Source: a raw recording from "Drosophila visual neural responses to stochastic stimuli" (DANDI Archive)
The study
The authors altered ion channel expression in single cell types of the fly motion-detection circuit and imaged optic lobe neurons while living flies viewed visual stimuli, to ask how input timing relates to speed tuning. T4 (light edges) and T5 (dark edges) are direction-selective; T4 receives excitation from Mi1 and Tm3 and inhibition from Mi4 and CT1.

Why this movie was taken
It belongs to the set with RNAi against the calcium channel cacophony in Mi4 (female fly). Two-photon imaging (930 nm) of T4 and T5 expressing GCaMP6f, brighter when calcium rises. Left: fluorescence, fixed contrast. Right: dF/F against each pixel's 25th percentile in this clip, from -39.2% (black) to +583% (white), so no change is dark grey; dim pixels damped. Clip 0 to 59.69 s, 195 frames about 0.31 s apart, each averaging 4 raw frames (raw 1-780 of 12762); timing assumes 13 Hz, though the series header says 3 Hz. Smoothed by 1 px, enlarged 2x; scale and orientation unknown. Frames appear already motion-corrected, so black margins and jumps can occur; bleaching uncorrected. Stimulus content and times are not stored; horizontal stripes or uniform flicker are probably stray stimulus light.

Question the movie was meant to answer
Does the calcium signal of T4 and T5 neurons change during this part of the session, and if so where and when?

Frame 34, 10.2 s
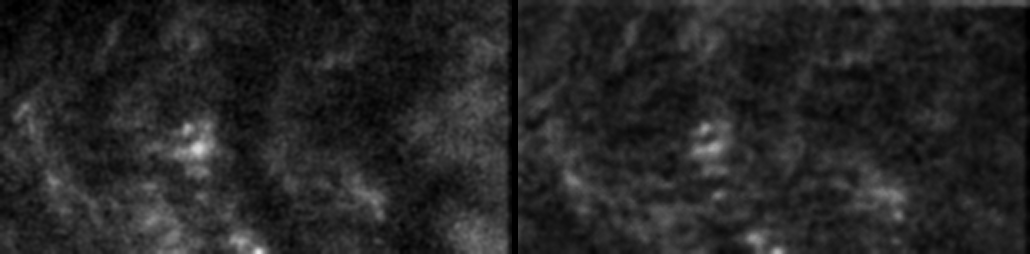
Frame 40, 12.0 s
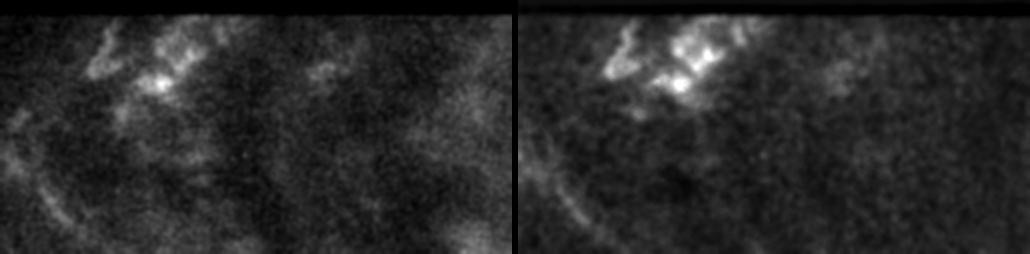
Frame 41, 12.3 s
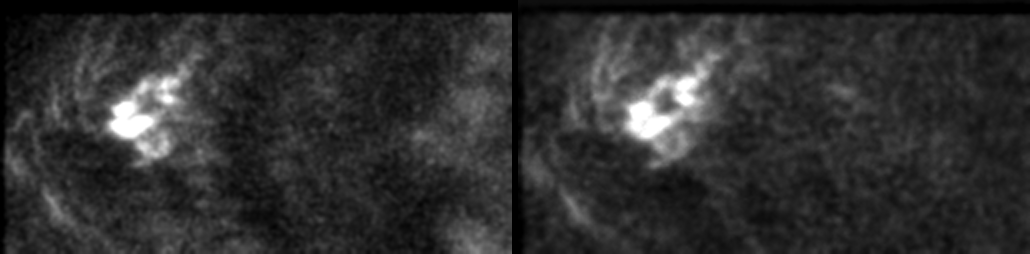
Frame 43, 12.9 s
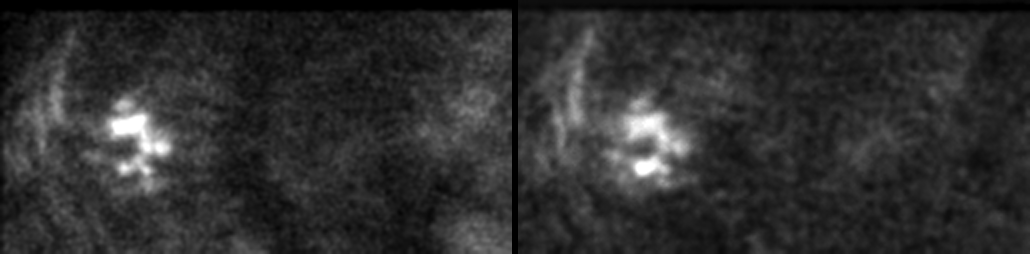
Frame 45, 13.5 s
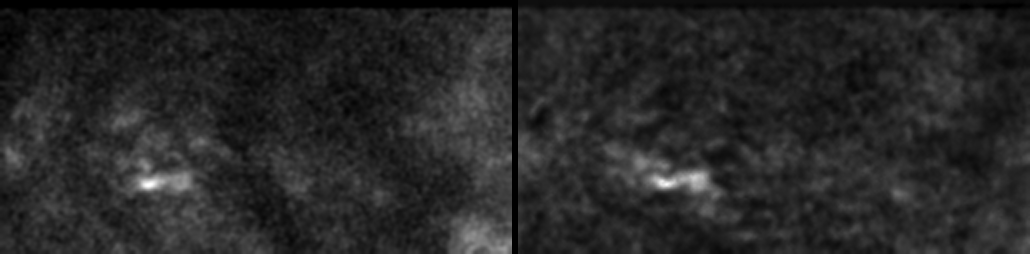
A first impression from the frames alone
Sites tuned to the opposite direction may fire first when the light edge appears. Seen: before the first wave (upper to lower border), the gap-side beads brighten at 9.2-10.5 s. These beads are weak in the first two waves and strong in the third and fourth. At the start of the third wave (lower to upper border) the edge-side cluster, which is strong in the downward waves, is already intense at 33.5 s. It then lies mid-neuropil, while the compartment across the gap is active only at the lower border. The early site is therefore out of register with the travelling front both times. The two falling-glow waves show no equally clear opposite-site lead. Inference: T4 terminals of the opposite preferred direction may give an early, poorly directional response to the brightening. In established models Mi4 supplies inhibition that helps suppress unwanted T4 responses, so weakened Mi4 release could leave such a response. Alternatives are receptive fields elsewhere on the screen, a change of focus, or the cluster simply responding to both directions.

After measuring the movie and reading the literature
Opposite-tuned motion sites light up early
In one fly, a patch of motion-sensing sites that mostly prefer the opposite direction glowed about two seconds before a light-driven wave reached the region, and did so at both of the two such brightenings in the clip, but the cause was not tested.

The tests that would settle this cannot be run here: there is no stimulus file, receptive-field map or full-field step, and only one genetic control. What follows is therefore an observation in one fly.

T4 and T5 calcium was imaged during slow brightening and darkening sweeps. The first reader saw gap-side sites, which prefer the opposite sweep, glow before the first wave. They do: the beads peak at +1.7 dF/F at 10.2 s and fade before wave 1 runs from 11.4 to 13.5 s, yet respond strongly only in waves 3 and 4. The event returns at 58 s, in 2 of 2 such brightenings, with nearly the same map (r = 0.83). In the left neuropil, 78% of pixels active both times are stronger in wave 3 than wave 1, beyond a spatial null (p = 0.016); over the whole field the bias is not significant (75%, p = 0.058) and across the gap there is none.

The reader's picture was too narrow. Sites preferring wave 1 also brighten, and the early map resembles the sustained bright-screen maps more than wave 3. The event is mostly, not purely, opposite-tuned.

The second half, the cluster at the start of wave 3, is real but weaker. It responds to both light directions and is about 1 s ahead of most gap-side sites if wave 3 reverses wave 1. Mixed subtypes could explain it. The falling-glow waves show no clear opposite lead.

Stray light in another fly suggests that the event falls in the first of two brightening steps and the wave in the second. An ON response to distant or scattered light is my best guess: peak order within the event does not recur (r = -0.15), unlike a travelling edge. Receptive fields elsewhere remain a serious rival, because the active area drifts downward. In fly 3163 an early event also recurs, but its order repeats (r = 0.50) and runs against wave 3, as for a real edge, and its opposite bias is not significant. So the opposite-site effect repeats in 0 of 5 other movies. The Mi4 explanation has one supporting fly of three Mi4-cacophony flies; views and signal strength differ, so absence elsewhere is weak evidence too.

Motion and detector stray light do not account for it. Frame averaging is too short, but overlapping cells in one plane could mix. Disinhibited T4 flash and null-direction responses are known after C2 or C3 block (PMC13211874). The source paper could not be opened.

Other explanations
1. Receptive fields elsewhere, edge really over these cells (about 27%). For: centroid drift; in fly 3163 the early order recurs (r 0.50) and runs opposite to w3 order (r -0.36, -0.51), as a real edge would give. Against in the main fly: no repeatable order (r -0.15), and the beads' w3 time predicts about 12.7 s in w1, if w3 is the exact reverse of w1 (unproved).
2. Mi4 knockdown unmasks null-direction or non-directional T4 responses (about 8%). For: the main fly carries it and the single Tm3 control shows nothing early (-0.1 grey levels). Against: opposite bias in 1 of 3 Mi4-cacophony flies; absent in the weak TNT fly; efficacy unknown.
3. Mixed or diagonally tuned subtypes, including T5, sharing pixels (about 17%); good for the cluster and fibres (PMC8769539).
4. Focus, motion or stray light on the detector (about 3%): it repeats under different motion and is site-specific.

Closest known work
Nearest, PMC13211874 (passages opened): blocking the GABAergic cells C2 or C3 disinhibits T4 responses to full-field flashes and raises non-preferred or null-direction responses. Same: non-directional ON responses at T4 terminals. Differs: C2/C3, not Mi4; flashes and bars; many flies with controls. What is left as new: only an early response, ahead of a slow sweep, at mostly opposite-preferring sites in one Mi4-cacophony fly.
PMC5582866 (passages opened): T4/T5 null-direction suppression, Mi4 on the null side of the dendrite, blocking tests proposed; no Mi4 knockdown.
PMC8769539 (passages opened): six T4/T5 subtypes, diagonal tuning, overlapping receptive fields; bears on rival 3.
PMC5435463 (search opening only): T4 connectome, inhibitory inputs at dendrite bases.

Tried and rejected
Brain motion: the large jump follows the event and the repeat has none. Detector stray light: about 10 grey levels against a bead rise of about 67. Chance single event: it recurs. Processing: averaging 4 raw frames blurs time to 0.31 s, too little for a 2 s lead, though it blurs the cluster's 1 s lead and its two w3 bumps; per-pixel 25th-percentile scaling affects only the right panel, while all measurements use the left one; a single optical plane could mix overlapping cells or subtypes in one pixel, which is not excluded; the 60 s excerpt leaves n=2 and cuts off the second wave. My earlier claim that fly 3163 repeats the finding: withdrawn after a check (p=0.38, and an edge-like order). That the 58 s sweep copies the 8 s sweep exactly: unproved; the control's wave comes sooner in it. Mirror reflection with reversed motion: the centroid moves down, not up. Compartments not assigned to lobula or lobula plate.

